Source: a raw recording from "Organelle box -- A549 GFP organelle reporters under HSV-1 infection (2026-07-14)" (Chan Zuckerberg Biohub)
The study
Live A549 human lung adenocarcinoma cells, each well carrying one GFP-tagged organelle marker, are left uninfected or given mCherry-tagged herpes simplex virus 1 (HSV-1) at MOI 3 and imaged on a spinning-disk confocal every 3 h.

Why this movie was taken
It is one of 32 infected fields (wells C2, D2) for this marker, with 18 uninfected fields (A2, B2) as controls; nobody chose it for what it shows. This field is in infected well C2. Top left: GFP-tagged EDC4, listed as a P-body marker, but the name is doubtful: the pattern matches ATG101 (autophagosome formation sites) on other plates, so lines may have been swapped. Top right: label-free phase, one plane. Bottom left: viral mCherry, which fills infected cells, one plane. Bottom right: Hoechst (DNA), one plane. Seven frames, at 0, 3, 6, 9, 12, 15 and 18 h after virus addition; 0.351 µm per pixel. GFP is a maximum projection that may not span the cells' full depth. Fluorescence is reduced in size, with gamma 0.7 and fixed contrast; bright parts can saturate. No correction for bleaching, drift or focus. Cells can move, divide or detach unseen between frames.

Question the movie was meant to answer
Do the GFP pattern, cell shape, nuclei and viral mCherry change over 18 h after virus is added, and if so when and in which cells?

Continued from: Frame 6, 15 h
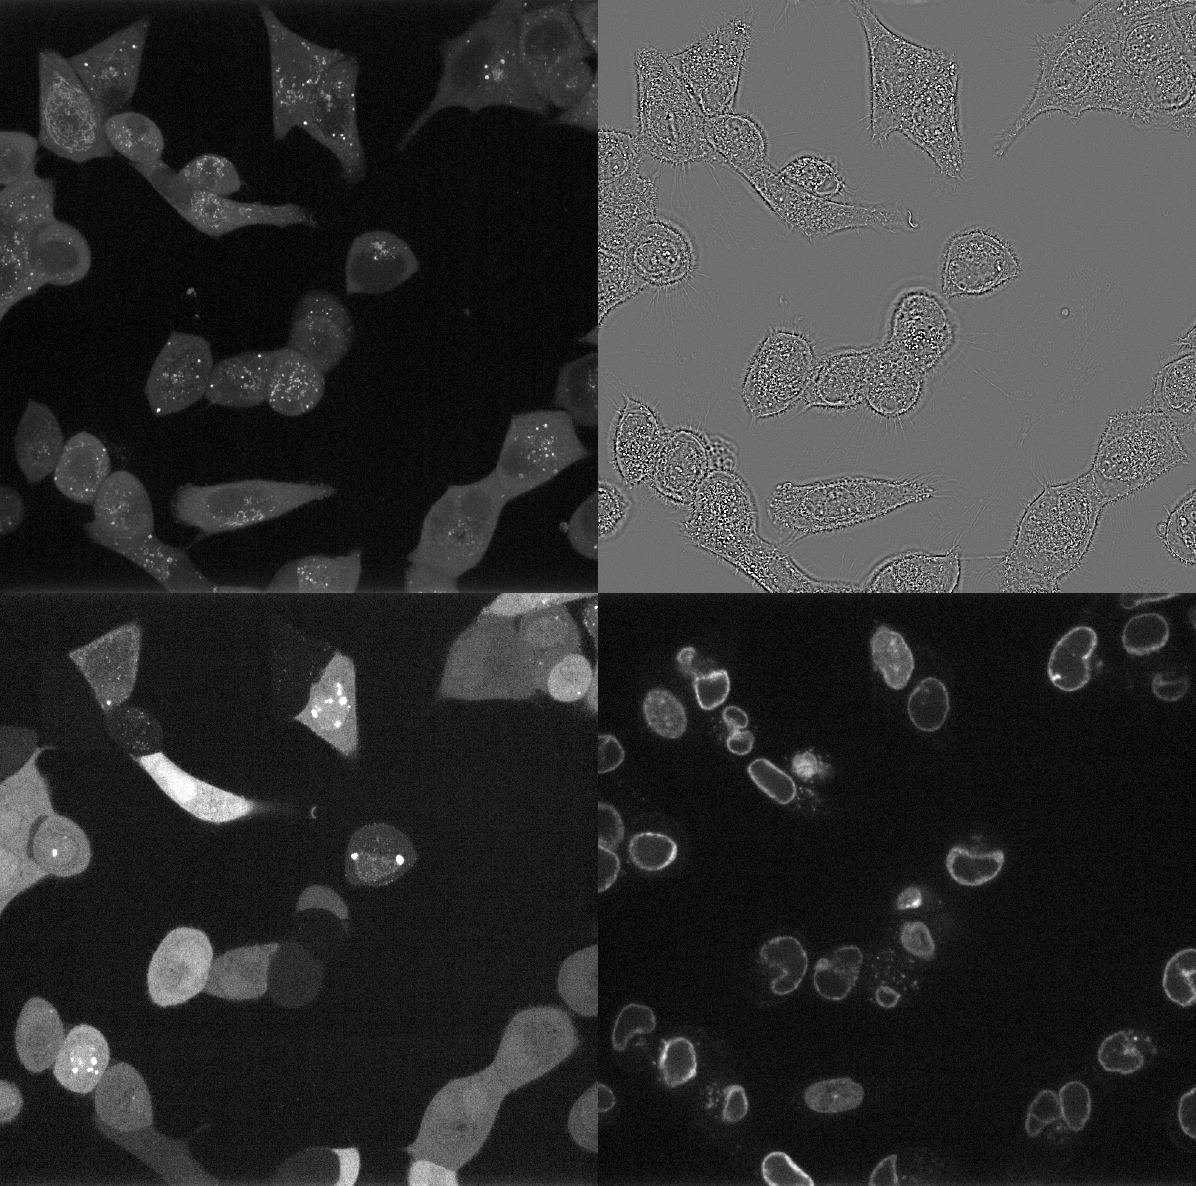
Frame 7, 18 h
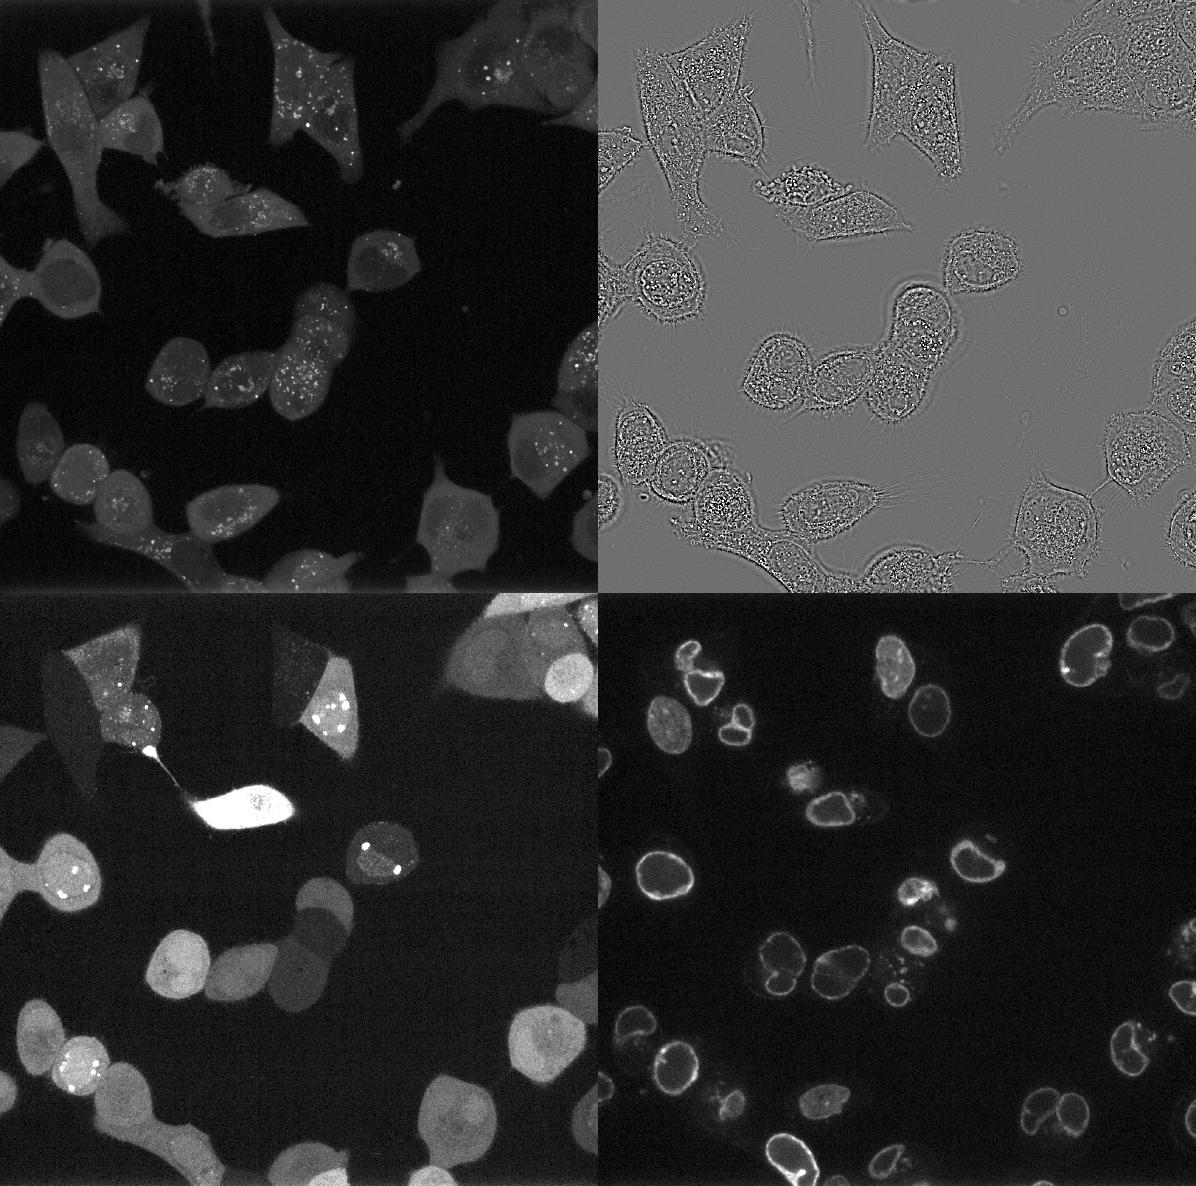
Infection is now well into its late phase: viral protein keeps accumulating in most infected cells, though it has levelled off in a few, as cells shorten and part from neighbours. The spindle cell, now saturated with mCherry, has lost its long process and pulled off the upper-left group, leaving a taut tether. A vesicle-rich patch beside its nucleus excludes mCherry. The lower-right pair has also separated to a thin strand as one partner brightens sharply. In the round cell at the left edge, the rimmed nucleus has swollen from about 200 to 340 µm² and one mCherry focus has become three, consistent with growing replication compartments and viral assembly or aggregation.

The mCherry-negative GFP-arc cell is blebbing around a nucleus that has been small and dense since 0 h, and is probably dying; abortive infection or bystander stress could explain it.

The flat upper-left cell has elongated and its wavy GFP network is gone, leaving diffuse signal and few puncta, so that rearrangement was transient. Its mCherry has roughly tripled to a clear cell-wide signal while its nucleus stays textured, so it is probably a late-infected cell; the lower spindle cell is still mCherry-negative with a textured nucleus.

GFP puncta persist in most infected cells but are sparser: the left-edge round cell has lost nearly all of its own, and the field has 58% fewer than at 0 h. Shrinking cells and a limited projection depth could account for much of this, since puncta per area of cell are unchanged.

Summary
HSV-1 sends its DNA into the nucleus, where it is expressed and copied. In other work, growing replication compartments push host chromatin to the envelope (PMC6832731). At 0 h these A549 cells were flat, joined and mCherry-negative, with textured nuclei and many GFP puncta. By 3 h some had retracted before any reporter, and one nucleus was probably already hollowing. At 6 h the first faint mCherry appeared in about seven cells, already as foci in one; the brightest had Hoechst-rimmed nuclei, and retraction was widespread. By 9 h at least a dozen cells were positive. From 12 to 18 h viral protein accumulated, more cells turned positive, foci grew or multiplied and some nuclei swelled. Cells separated unevenly, since some re-spread or elongated before shortening again. They did not progress together: a few kept textured nuclei to 18 h, two of them with low but rising mCherry, and the GFP-arc cell was blebbing and probably dying without mCherry. GFP puncta persisted in most cells but became fewer.

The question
Viral mCherry changes clearly: first at 6 h, widespread by 9 h, still rising in most infected cells at 18 h. Nuclei change in most infected cells, from texture to a rim, starting by 6 h and probably at 3 h in one, sometimes before mCherry. Cell shape changes from 3 h: cell cover falls from 69 to 30%. Two uninfected fields instead filled in (71 to about 100%, 54 to 90%), gained nuclei and showed no mCherry, whereas infected fields from both wells retracted. So virus is the likely cause of the retraction, including in cells not yet mCherry-positive. GFP puncta in the field fall by 58% with a similar number of nuclei, while they rise by 25 to 37% in the uninfected fields. Their density per area of cell hardly changes, and a contracted mCherry-negative cell loses them too, so cell shrinkage and projection depth may explain much of the fall. The main rearrangements, at 9 and 15 h, were in cells with little or no mCherry. Because the marker's identity is doubtful, I cannot say whether P-bodies or autophagosome sites were affected.

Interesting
1. Viral mCherry forms foci in some cells but stays smooth in others, regardless of brightness. At 9 h the dim sphere had nuclear puncta while the brighter two-lobed cell had none, and one cell had foci at 6 h, which weakens simple concentration-driven aggregation. Assembly stage, variation in the viral stock, or clumping of a tagged capsid protein, as seen with some VP26 fusions (PMC3432071), could explain it. The pattern is clear, the cause unknown. Test: identify the fusion, then stain for capsid and replication proteins.

2. One cell of the upper pair keeps a textured nucleus and only faint mCherry to 18 h, beside a strongly infected partner. Its signal rises from a trace at 12 h to about seven times that at 18 h, which favours late infection over a complete block; bound particles could add puncta. Single-cell work finds HSV-1 onset and expression very variable (PMC6570482). I am moderately sure of the delay. Test: ICP4 and ICP8 staining, viral DNA FISH and longer imaging.

3. The flat upper-left cell showed a wavy perinuclear GFP network only at 15 h, just as low mCherry rose above background. The protein may have moved briefly onto ER, mitochondria or filaments. This is one cell at one time, so confidence is low. Test: faster imaging with organelle markers, with and without virus, after verifying the line.

